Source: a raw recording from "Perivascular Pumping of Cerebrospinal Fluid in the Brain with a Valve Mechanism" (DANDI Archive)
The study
The authors imaged penetrating branches of the middle cerebral artery in living mice at two depths (0 and 100 µm), with air puffs to the whiskers to engage the blood-flow response to neural activity. The project asks how arterial wall motion could move cerebrospinal fluid along the spaces around these vessels.

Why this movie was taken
It is one of many recordings, not chosen for what it shows, and may be uneventful. Male C57BL/6JRj mouse 311, 80 days old, recording 8, cerebral cortex. Depth is 100 µm according to the session name; the file's stock description says 0 µm. There is one grayscale panel. FITC dye in the blood makes vessel lumens bright; the vessel wall and surrounding fluid are not labelled. The round profile near the centre is the artery in cross-section; other vessels lie around it. Baseline 0 to 30 s, air puffs 30 to 60 s, no stimulus 60 to 89 s (protocol timing). Each of the 178 frames averages 57 raw frames (about 0.5 s), so heartbeat pulsation is not resolved. Comb-like edges are a scan artefact. Contrast is fixed, motion and bleaching are uncorrected, and the scale is not recorded.

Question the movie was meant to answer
Does the artery's lumen width change across the baseline, air-puff and post-stimulus periods, and if so when and how?

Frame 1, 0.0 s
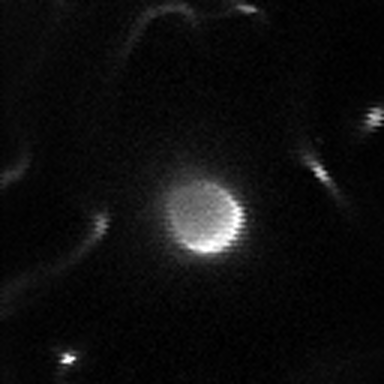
A penetrating arteriole carries blood from the pial branches of the middle cerebral artery down into the cortex. Its endothelium is wrapped by rings of smooth muscle whose tone sets lumen width. Outside that ring lies a fluid-filled space bordered by astrocyte endfeet. Wall, fluid and endfeet are unlabelled here, so only the FITC-filled plasma reports their behaviour.

In other work, whisker stimulation activates barrel cortex neurons, whose signals (nitric oxide, prostanoids, potassium), together with hyperpolarisation spreading through the endothelium, relax the muscle within a second or two. The lumen widens and brings in more blood, and the moving wall could displace the surrounding fluid. Arterioles also drift in calibre spontaneously at about 0.1 Hz, so a puff response must stand out from that.

At the start of baseline, the artery is open and perfused: dye fills a nearly circular lumen, roughly seven to ten times wider than the sharply focused capillary-sized vessels around it. The brighter crescent along one side probably reflects a slight tilt of the vessel, leaving less light-absorbing blood above that side, though a plasma-rich layer beside the wall could contribute. A single frame gives a reference width but cannot show how constricted the muscle is.

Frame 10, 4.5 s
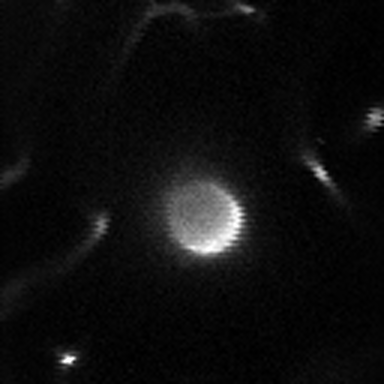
The arteriole's smooth muscle is holding a steady tone: over these first 4.5 s of baseline the dye-filled lumen keeps the same width and near-circular outline, with edge differences no larger than the flicker between neighbouring frames. Constant calibre means that the muscle's active tension and the blood pressure stretching the wall stay in balance, probably through sustained calcium entry and myosin activity in the muscle cells. Heartbeat stretching of the wall presumably continues but is averaged away.

This stretch covers less than half of a typical 0.1 Hz vasomotion cycle, so it cannot yet rule out slow spontaneous drift. The neighbouring small vessels also stay filled and in place, so the tissue is stable enough for width comparisons. The bright crescent stays on the same side of the lumen, which fits a fixed tilt of the vessel but does not exclude a persistent plasma-rich layer.

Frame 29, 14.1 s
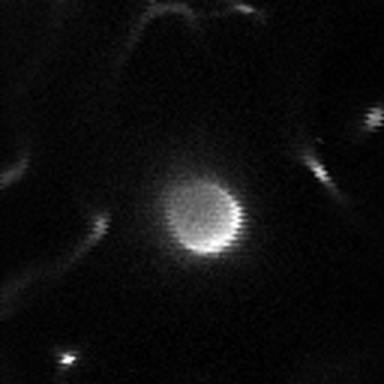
The arteriole's smooth muscle keeps its tone steady through a further 9.6 s of baseline: the dye-filled lumen stays the same width to within a few percent, and its small edge changes come and go without building in either direction. The record now spans more than one full cycle of typical 0.1 Hz vasomotion, so the earlier reservation can be narrowed: no large spontaneous oscillation is under way. A small one could still hide within the soft edge on the lumen's dimmer side.

Such quiet probably means that calcium activity in the muscle cells is not swinging together strongly enough to move the wall, and that neural and arousal-related drive is fairly constant. Anaesthesia, if used, could contribute. With so little net wall movement, slow dilation and constriction would displace little of the surrounding fluid here, though averaged-out heartbeat motion remains untested. This gives the coming air puffs a stable reference width.

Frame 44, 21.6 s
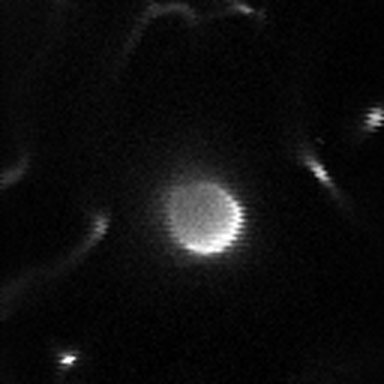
The arteriole's smooth muscle still holds its tone: over these 7.5 s of baseline the lumen keeps its width to within a few percent, and the small shifts at its upper and lower edges are no larger than the flicker between neighbouring frames. The quiet record now covers about two cycles of typical 0.1 Hz vasomotion, which strengthens the earlier reading that no large spontaneous oscillation is running. Slower drift remains possible.

The endothelium also appears to be keeping the FITC dye inside the vessels. The faint glow around the arteriole does not spread or brighten, so it is probably out-of-focus lumen light rather than dye leaking into the perivascular space. Slow leakage would be hard to see over this time. The neighbouring small vessels stay filled and in place, with no sign of a lasting interruption to their plasma supply.

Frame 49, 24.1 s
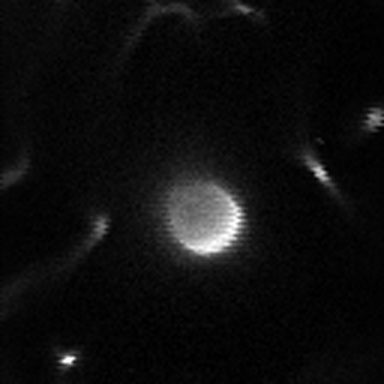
The arteriole's smooth muscle shows no clear change in tone over these 2.5 s. The lumen's mean diameter reads about half to one percent smaller than at 21.6 s, with the upper edge and the crescent-side flank very slightly farther in and the other edges unmoved. That lies within the one percent range over which the lumen has wandered since the start, so it is no sign of either relaxation or constriction. A slight change in focal depth within a tilted vessel could produce it too.

The neighbouring capillary-sized vessels keep their positions, so sideways tissue motion is small. Their slight brightness changes do not show altered flow to the tissue, since red cells passing through a narrow capillary continually change how much dye-filled plasma it holds. The air puffs are still about 6 s away by protocol timing, so any movement here belongs to the baseline variability that a whisker response would have to exceed.

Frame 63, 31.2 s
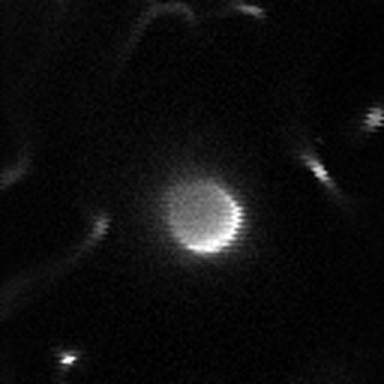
The arteriole's smooth muscle keeps its tone through the end of baseline and about 1.2 s past the protocol start of the air puffs, with no dilation yet. The lumen's diameter stays within about one percent of its earlier value, and the lower edge lies at most very slightly higher than at 24.1 s.

The lack of widening does not mean the whisker signal failed. In other work, arterioles begin to relax only after a lag of roughly half a second to two seconds, while vasodilator signals lower muscle calcium and the wall yields, and peak within several seconds (PMC9780254 reports the peak within the first 5 s). The neurons may already be responding, but nothing here reports their activity.

A capillary segment far from the arteriole abruptly fills along more of its length at about 27 s, before the puffs, and stays that way. Neither the arteriole nor the other capillaries change abruptly with it, so a local redistribution of red cells and plasma in that one capillary is likelier than a shift of the whole focal plane. More plasma in the segment would make it brighter without showing how fast blood moves through it.

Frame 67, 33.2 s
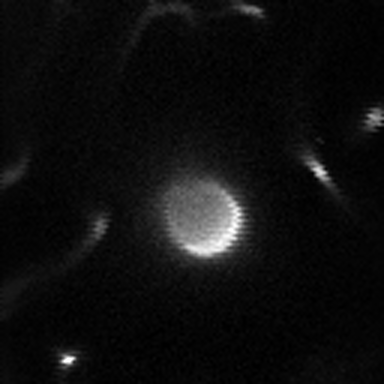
The arteriole's smooth muscle is very probably starting to relax, about 2 to 3 s after the protocol start of the air puffs. The lumen is roughly 4% wider than at 31.2 s: its lower and left-hand edges have moved outward while the opposite edges stayed nearly in place. Nearly all of the change comes in the last half second. Because the diameter increases in both directions, sideways drift cannot explain it. The whole lumen also dims by a few percent, which a wider column of light-absorbing blood above this plane could cause, though a focal shift in the tilted vessel could contribute.

The delay is at the slow end for neurovascular coupling in other work, where vasodilator signals and endothelial hyperpolarisation lower muscle calcium and blood pressure then stretches the softened wall. Neither is measured here. The step is several times larger than any excursion in baseline, but a single half-second frame must persist or grow to count as a response. If real, the advancing wall is pressing on the surrounding fluid or tissue: the nearest capillary tip, beside the dimmer flank, shifts slightly away from the arteriole in the same frame.

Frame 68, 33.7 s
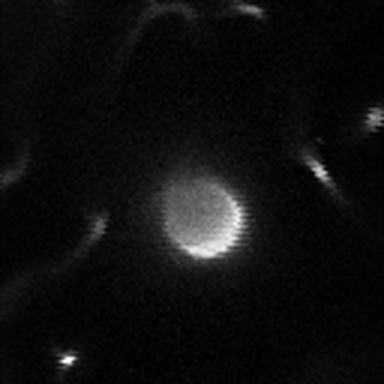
The arteriole's smooth muscle is continuing to relax. In this half second the lumen widens by roughly another 3 to 4%, to about 7 to 8% above its 31.2 s width. The crescent-side flank and the lower edge move out most, the dimmer flank less, and the soft upper edge hardly at all. The gain at 33.2 s has therefore persisted and grown, which makes a response to the puffs, now about 3.7 s old by protocol timing, much more likely than baseline flicker.

Opposite flanks moving apart are what blood pressure would produce as it stretches a softening wall, and sideways drift cannot do this. The whole lumen dims along with the crescent, as expected if more haemoglobin lies in the light path of a wider vessel; a focal change still could contribute.

The advancing wall must displace fluid in the surrounding space or push tissue. The tissue is yielding: the nearest capillary tip, next to the dimmer flank, has moved away from the arteriole by roughly half the distance that flank has advanced. The fluid itself is unlabelled, so its share cannot be seen.

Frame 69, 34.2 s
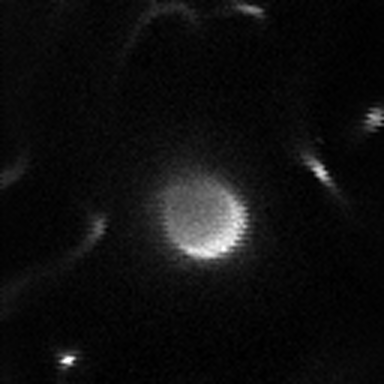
The arteriole's smooth muscle keeps relaxing, about 4.2 s after the protocol start of the puffs. The lumen gains roughly another 2 to 3%, reaching about 10% above its 31.2 s width, and each half-second gain is now smaller than the last. Three successive gains in one direction far exceed anything in the baseline, so flicker is not a tenable explanation. The timing fits a whisker response, although this trial alone cannot exclude a spontaneous dilation.

The wall yields unevenly: the crescent-side flank and the lower edge move out most, the dimmer flank less, and the upper edge hardly at all. Stiffer tissue or a narrower fluid space on the still side could cause this, as could a slight shift of the whole vessel while it widens. The whole lumen is now about a tenth dimmer, probably because more light-absorbing blood lies above this plane.

The tissue beside the dimmer flank is pushed outward with the wall. The nearest capillary tip has moved away by just over half of that flank's advance, within the 20 to 80% reported for tissue around dilating arterioles in awake mice (PMC7441569). The fluid space is therefore not absorbing all of the wall's motion.

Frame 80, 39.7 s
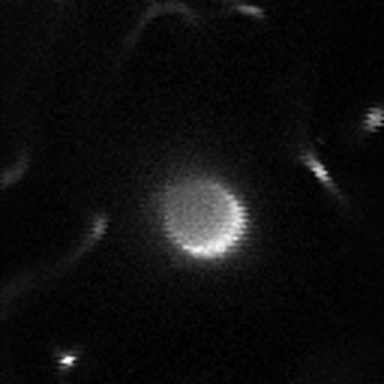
The arteriole's smooth muscle completes its relaxation, holds the vessel open briefly, and then begins to regain tone while the puffs continue by protocol. The lumen reaches about 10 to 11% above baseline by 34.7 s and stays there until about 37.7 s. Over the next two seconds it narrows to about 8%, with both flanks and the lower edge drawing inward together. This inward movement goes in one direction across successive frames and is well beyond flicker.

A rise of about two seconds, a plateau of about three and then a decline are what an adapting whisker response would give, though one recording cannot exclude a slow spontaneous dilation. Barrel cortex firing usually falls during repeated whisker stimulation, so vasodilator drive has probably weakened and let muscle calcium and active tension recover. Neither is measured.

The wall displaced most fluid during the rise and little during the plateau; as it now retreats it would start to draw fluid back. The nearest capillary tip, pushed outward during the rise, is already easing back toward the arteriole, so the tissue is recoiling with the wall.

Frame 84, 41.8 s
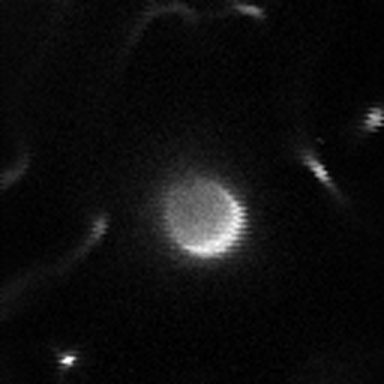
The arteriole's smooth muscle keeps regaining tone over these 2.1 s, about 12 s after the protocol start of the puffs. The lumen narrows from about 8% to between 5 and 6% above baseline. Both flanks, the lower edge and the upper edge all draw inward, so this is tightening around the whole ring rather than a one-sided edge change. The narrowing that began near 38 s has therefore continued, and about half of the peak dilation is now gone although the puffs should still be running.

This most simply means that vasodilator drive has fallen as the neural response adapts, while muscle calcium and active tension recover against blood pressure. A myogenic reaction of the muscle to being stretched could add to it. None of these is measured here.

The nearest capillary tip moves back toward the arteriole over the same interval, so the tissue follows the retreating wall. That rules out a simple brightness change as the source of the narrowing, and suggests that fluid around the vessel is being drawn back gradually.

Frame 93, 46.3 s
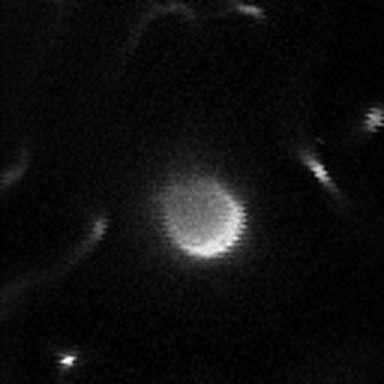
The arteriole's smooth muscle goes on tightening until about 44 s, then relaxes a little again. The lumen falls to about 4% above baseline near 43.8 s, and from about 45 s it reopens to a little over 6% by 46.3 s, so the two ends of this interval look alike although the vessel narrowed and widened in between. The reopening comes mainly from the dimmer flank and the lower edge; the crescent-side flank stays put.

The nearest capillary tip follows the same course, returning toward the arteriole until about 44 s and then being pushed away once more. That agreement makes a real second relaxation much likelier than a change of focus alone, although the lumen again dims slightly as it did during the first rise.

A renewed fall in muscle calcium about 15 s into the puffs could come from a fresh burst of neural activity, from arousal or movement, or from vasomotion in an already active vessel; this movie reports none of them. The wall's reversal would push surrounding fluid outward a second time, but less than the first opening did.

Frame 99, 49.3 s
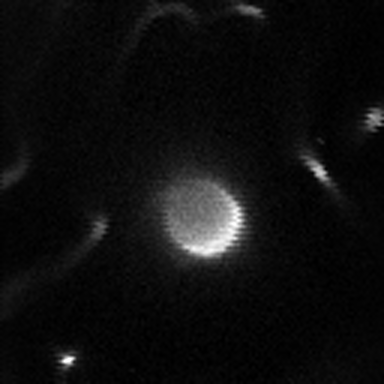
The arteriole's smooth muscle ends its small second relaxation and tightens again, about 19 s after the protocol start of the puffs. The lumen peaks near 6 to 7% above baseline at about 46.8 s and has narrowed to about 4% by 49.3 s, with the flanks and lower edge easing inward. The second opening therefore lasted only a few seconds, and the vessel is back near the width it had at 44 s.

The lumen and its crescent also brighten again as the vessel narrows, reversing the earlier dimming. This is what less light-absorbing blood in the light path would do, although a small focal change could add to it. The nearest capillary tip moves back toward the arteriole over the same seconds, which supports a real calibre change.

Less than half of the original dilation now remains while the puffs continue by protocol. Recovering muscle calcium as the neural response adapts would explain the overall decline, with the brief reopening riding on top of it; neither is measured. The retreating wall would again draw some surrounding fluid back.

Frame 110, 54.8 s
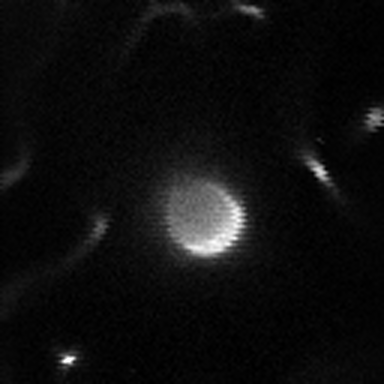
The arteriole's smooth muscle continues to regain tone over these 5.5 s, about 25 s after the protocol start of the puffs. The lumen narrows slowly from about 4% to about 2% above baseline. The lower edge, the dimmer flank and the soft upper edge all draw in, while the crescent-side flank stays put. Most of the ring takes part, so constriction is likelier than a shift of the vessel or of focus.

Only about a fifth of the peak dilation now remains, even though the puffs should still be running. Whatever vasodilator drive the whiskers still provide is therefore nearly balanced by muscle tension. An adapting neural response probably explains this best. In awake mice, penetrating arterioles instead tend to widen further late in a 30 s whisker stimulus, with help from astrocyte calcium (PMC9780254); no such late widening has appeared here so far. Neither neurons nor astrocytes are reported by this dye.

The wall moves inward so slowly that surrounding fluid would be drawn back only gently.

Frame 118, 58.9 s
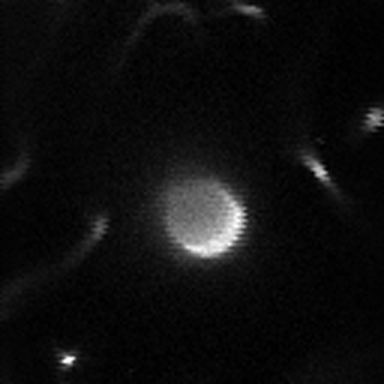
The arteriole's smooth muscle stops tightening and begins to relax again, just before the protocol end of the puffs. The lumen stays at its narrowest since the first rise, about 2 to 3% above baseline, until about 57.3 s. It then widens in successive frames to nearly 5% by 58.9 s. The flanks, the lower edge and the soft upper edge all move outward, so the whole ring is yielding.

This is a new dilation starting from a nearly recovered vessel rather than a fluctuation on a sustained opening. The nearest capillary tip starts to move away from the arteriole again, and the lumen dims slightly, both as in the first rise.

A late fall in muscle calcium could come from the slower, astrocyte-assisted phase of the whisker response that other work describes 20 to 30 s into stimulation (PMC9780254), from arousal or movement, or from spontaneous vasomotion. Nothing here separates them. The wall would again be pushing fluid outward, so far less than during the first opening.

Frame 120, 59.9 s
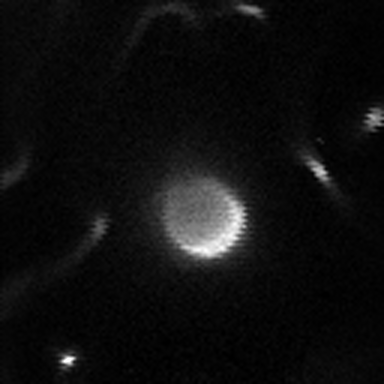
The arteriole's smooth muscle is clearly relaxing a second time as the puffs reach their protocol end. The lumen widens from nearly 5% to about 7% above baseline within this second. The dimmer flank moves out most, the lower edge next, and the crescent-side flank and upper edge less.

This continues the rise that began about 2 s earlier, and the combined gain of 4 to 5% is far above flicker. All sides of the ring move outward, and the nearest capillary tip keeps being pushed away, so neither sideways drift nor a focal shift in the tilted vessel explains it well.

Because the widening began before 60 s, it cannot be a response to the puffs stopping if the protocol timing is exact. A late phase of the whisker response, an arousal change or a spontaneous fall in muscle calcium remain possible; none is measured. The vessel therefore enters the post-stimulus period dilating rather than recovering, and its wall is again moving fluid or tissue outward.

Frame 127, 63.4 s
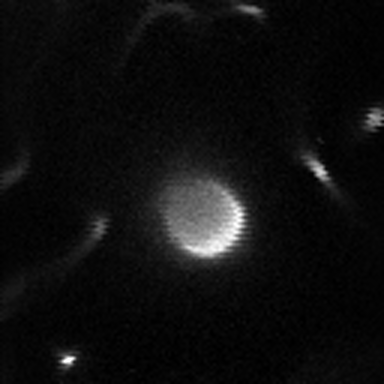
The arteriole's smooth muscle finishes its second relaxation and begins to regain tone, about 3.4 s after the protocol end of the puffs. The lumen peaks between 7 and 8% above baseline at about 60.4 to 61.4 s, then narrows to about 5% by 63.4 s. Both flanks, the lower edge and the upper edge ease inward together, the dimmer flank most.

The second dilation is therefore a genuine rise and fall lasting several seconds, smaller and slower to develop than the first. The nearest capillary tip is pushed out to its farthest point of this episode at the peak and then returns with the wall. The lumen brightens again as the vessel narrows, as expected if less light-absorbing blood lies above this plane.

The decline follows within a second or two of the puffs' protocol end, so fading whisker drive could help the muscle's calcium and tension recover, but a self-limited spontaneous or arousal dilation would look the same. The retreating wall now draws surrounding fluid and tissue back.

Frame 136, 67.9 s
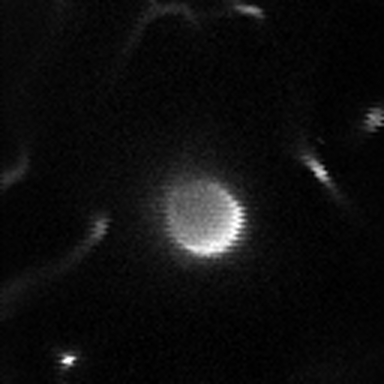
The arteriole's smooth muscle is regaining tone slowly, about 8 s after the protocol end of the puffs. The lumen narrows by roughly another 2%, from about 5% to about 3% above baseline. Both flanks, the lower edge and the upper edge all move inward by similar small amounts, so the ring is tightening evenly rather than on one side.

This continues the narrowing seen at 63.4 s, and the lumen is not yet fully back to its baseline width. Fading vasodilator drive would let muscle calcium and active tension recover gradually, making closure slower than the two-to-three-second opening; neither is measured. The nearest capillary tip also drifts back toward the arteriole, which makes a focal shift an unlikely explanation. In models of functional hyperemia, this contrast between fast dilation and slow return can itself give fluid movement a net direction (PMC9107702), though no fluid is visible here. Such slow retreat of the wall would draw surrounding fluid back only gently.

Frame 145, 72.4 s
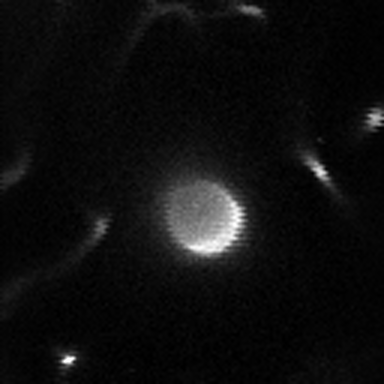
The arteriole's smooth muscle tightens a little further over these 4.5 s, so the recovery has slowed but not stopped. The lumen stays near 3% above baseline until about 70 s, then eases to between 1 and 2% by 72.4 s. The change is small in any single frame, but it continues the same direction; the lower edge and the dimmer flank account for most of it.

About 12 s after the protocol end of the puffs, the vessel has therefore nearly recovered its resting calibre. Muscle calcium and active tension are probably approaching balance with blood pressure again, with little vasodilator influence left, though neither is measured. A slow spontaneous change in tone could add to or mask so small a step. The nearest capillary tip is back near its baseline distance from the arteriole, so the tissue has recoiled along with the wall. With the wall moving so slowly, calibre change would draw back little surrounding fluid.

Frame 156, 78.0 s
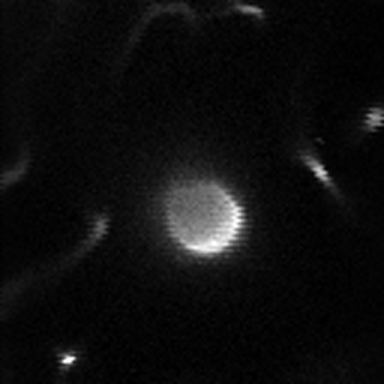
The arteriole's smooth muscle completes its return to resting tone over these 5.6 s, about 18 s after the protocol end of the puffs. The lumen loses roughly another 1%, reaching within about one percent of its baseline width by 75 s and staying there. The crescent-side flank and lower edge ease in slightly while the dimmer flank stays put. Each step is no larger than the flicker between neighbouring frames, so only the end point is secure.

This probably reflects the last, slow recovery of muscle calcium and active tension as vasodilator influence fades, though neither is measured. Complete closure has taken about 14 s from the second peak, several times longer than either opening. A slight focal change in the tilted vessel could account for part of so small a shift. The neighbouring vessels hold position, which makes sideways drift an unlikely mask for a larger change. The wall is nearly still, so slow calibre change would draw back little surrounding fluid.

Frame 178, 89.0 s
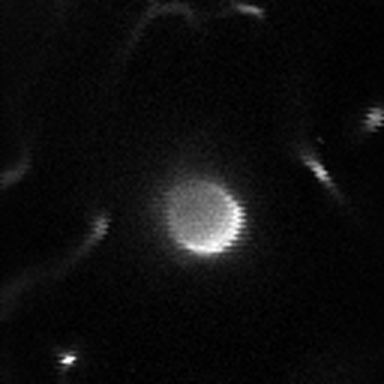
The arteriole's smooth muscle holds its resting tone steady over these last 11 s, to 29 s after the protocol end of the puffs. The lumen stays within about 1 to 2% of its baseline width and no edge moves beyond flicker, so the recovery seen by 78 s is complete and lasting. Active tension and blood pressure are probably balanced again; a residual dilation of about one percent cannot be separated from slow focal drift. With the wall almost still, slow calibre change would displace little surrounding fluid.

Across the recording, the clearest event is the roughly 10% widening 3 to 5 s after puff onset. It did not last through the puffs: from about 38 s the vessel narrowed, reopened briefly near 47 s, and was only about 2 to 3% above baseline at 57 s. A second dilation of 7 to 8% then began about 2 s before the protocol end of the puffs, peaked just after it, and faded by about 75 s. Quick opening and slower closure fit neurovascular coupling, but what triggered the second and smaller reopenings is not shown.

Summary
A penetrating arteriole sets its calibre by balancing smooth-muscle tension against blood pressure; FITC-filled plasma reports only the lumen, not the muscle, wall or perivascular fluid. From 0 to about 32.7 s the muscle held steady tone, with width constant to about one percent and no large 0.1 Hz vasomotion. From about 33 s, 3 s after the protocol start of the puffs, the muscle relaxed quickly, and the lumen was 10 to 11% wider by 34.7 s. It stayed there only until about 38 s, then narrowed while the puffs continued, with a brief reopening to 6 to 7% near 47 s, and was down to 2 to 3% by 57 s. A second dilation began at about 58 s, peaked at 7 to 8% near 60.4 s and faded slowly, reaching baseline to within about one percent by 75 s. The first rise fits neurovascular coupling, in which vasodilator signals lower muscle calcium, and the decline fits adaptation, although neither neurons nor calcium were measured. The nearest capillary was pushed away and drawn back in step with the arteriole, so the moving wall deformed the tissue; fluid flow itself was not seen.

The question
Yes, the lumen width changes: steady in baseline, transiently wider during the puffs, wider again around their end, and restored afterwards. The 33.2 to 34.7 s frames show the rise; the lumen is about 5 to 6% wide of baseline at 41.8 s, 4% at 43.8 s, 2% at 54.8 s, 7% at 59.9 s, 5% at 63.4 s and within about 1% from 75 s. Opposite flanks moved apart and later back, and the tissue moved with them, so neither drift nor focus explains the large changes. The lumen dims by up to 12% as it widens, so a fixed brightness edge would understate the peak (8% instead of 10 to 11%). Other recordings of the dataset, including one at the same depth in the same mouse, also begin to widen at about 33 s, which makes a spontaneous first dilation unlikely. The movie answers whether and when the width changes clearly, but not what caused the later rises.

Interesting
1. The response adapted and then returned: about three quarters or more of the first dilation was lost before a second one began about 2 s before the protocol end of the puffs. Another recording at this depth in the same mouse repeats the pattern, with rises near 33, 45 and 58 s, while other recordings place their later rises at different times. A late astrocyte-assisted phase (PMC9780254), arousal or movement could cause it; a response to puff offset would require the true timing to differ from protocol. Confidence: high that it happened, low on cause. Test: logged puff times, pupil and movement tracking, with puff trains of different lengths and astrocyte and muscle calcium imaging.

2. The capillary tip nearest the dimmer flank moves outward by about half of that flank's advance, follows every rise and fall with no resolvable delay, and does the same in the second recording of this mouse. A ratio of 20 to 80% has been measured around arterioles in awake mice (PMC7441569). Part of the wall motion is therefore passed to soft tissue, which limits how much fluid it can squeeze along the vessel. Confidence: high for the movement, moderate for its size, because the shift is small. Test: motion-corrected tracking with labelled endfeet and perivascular dye.

3. The whole lumen, crescent included, dims as the vessel opens and brightens as it closes. More light-absorbing blood above a wider vessel is the simplest reading; a higher red-cell fraction during hyperemia would look the same. Confidence: high that it changes, low on cause. Test: fast z-stacks with labelled red cells.

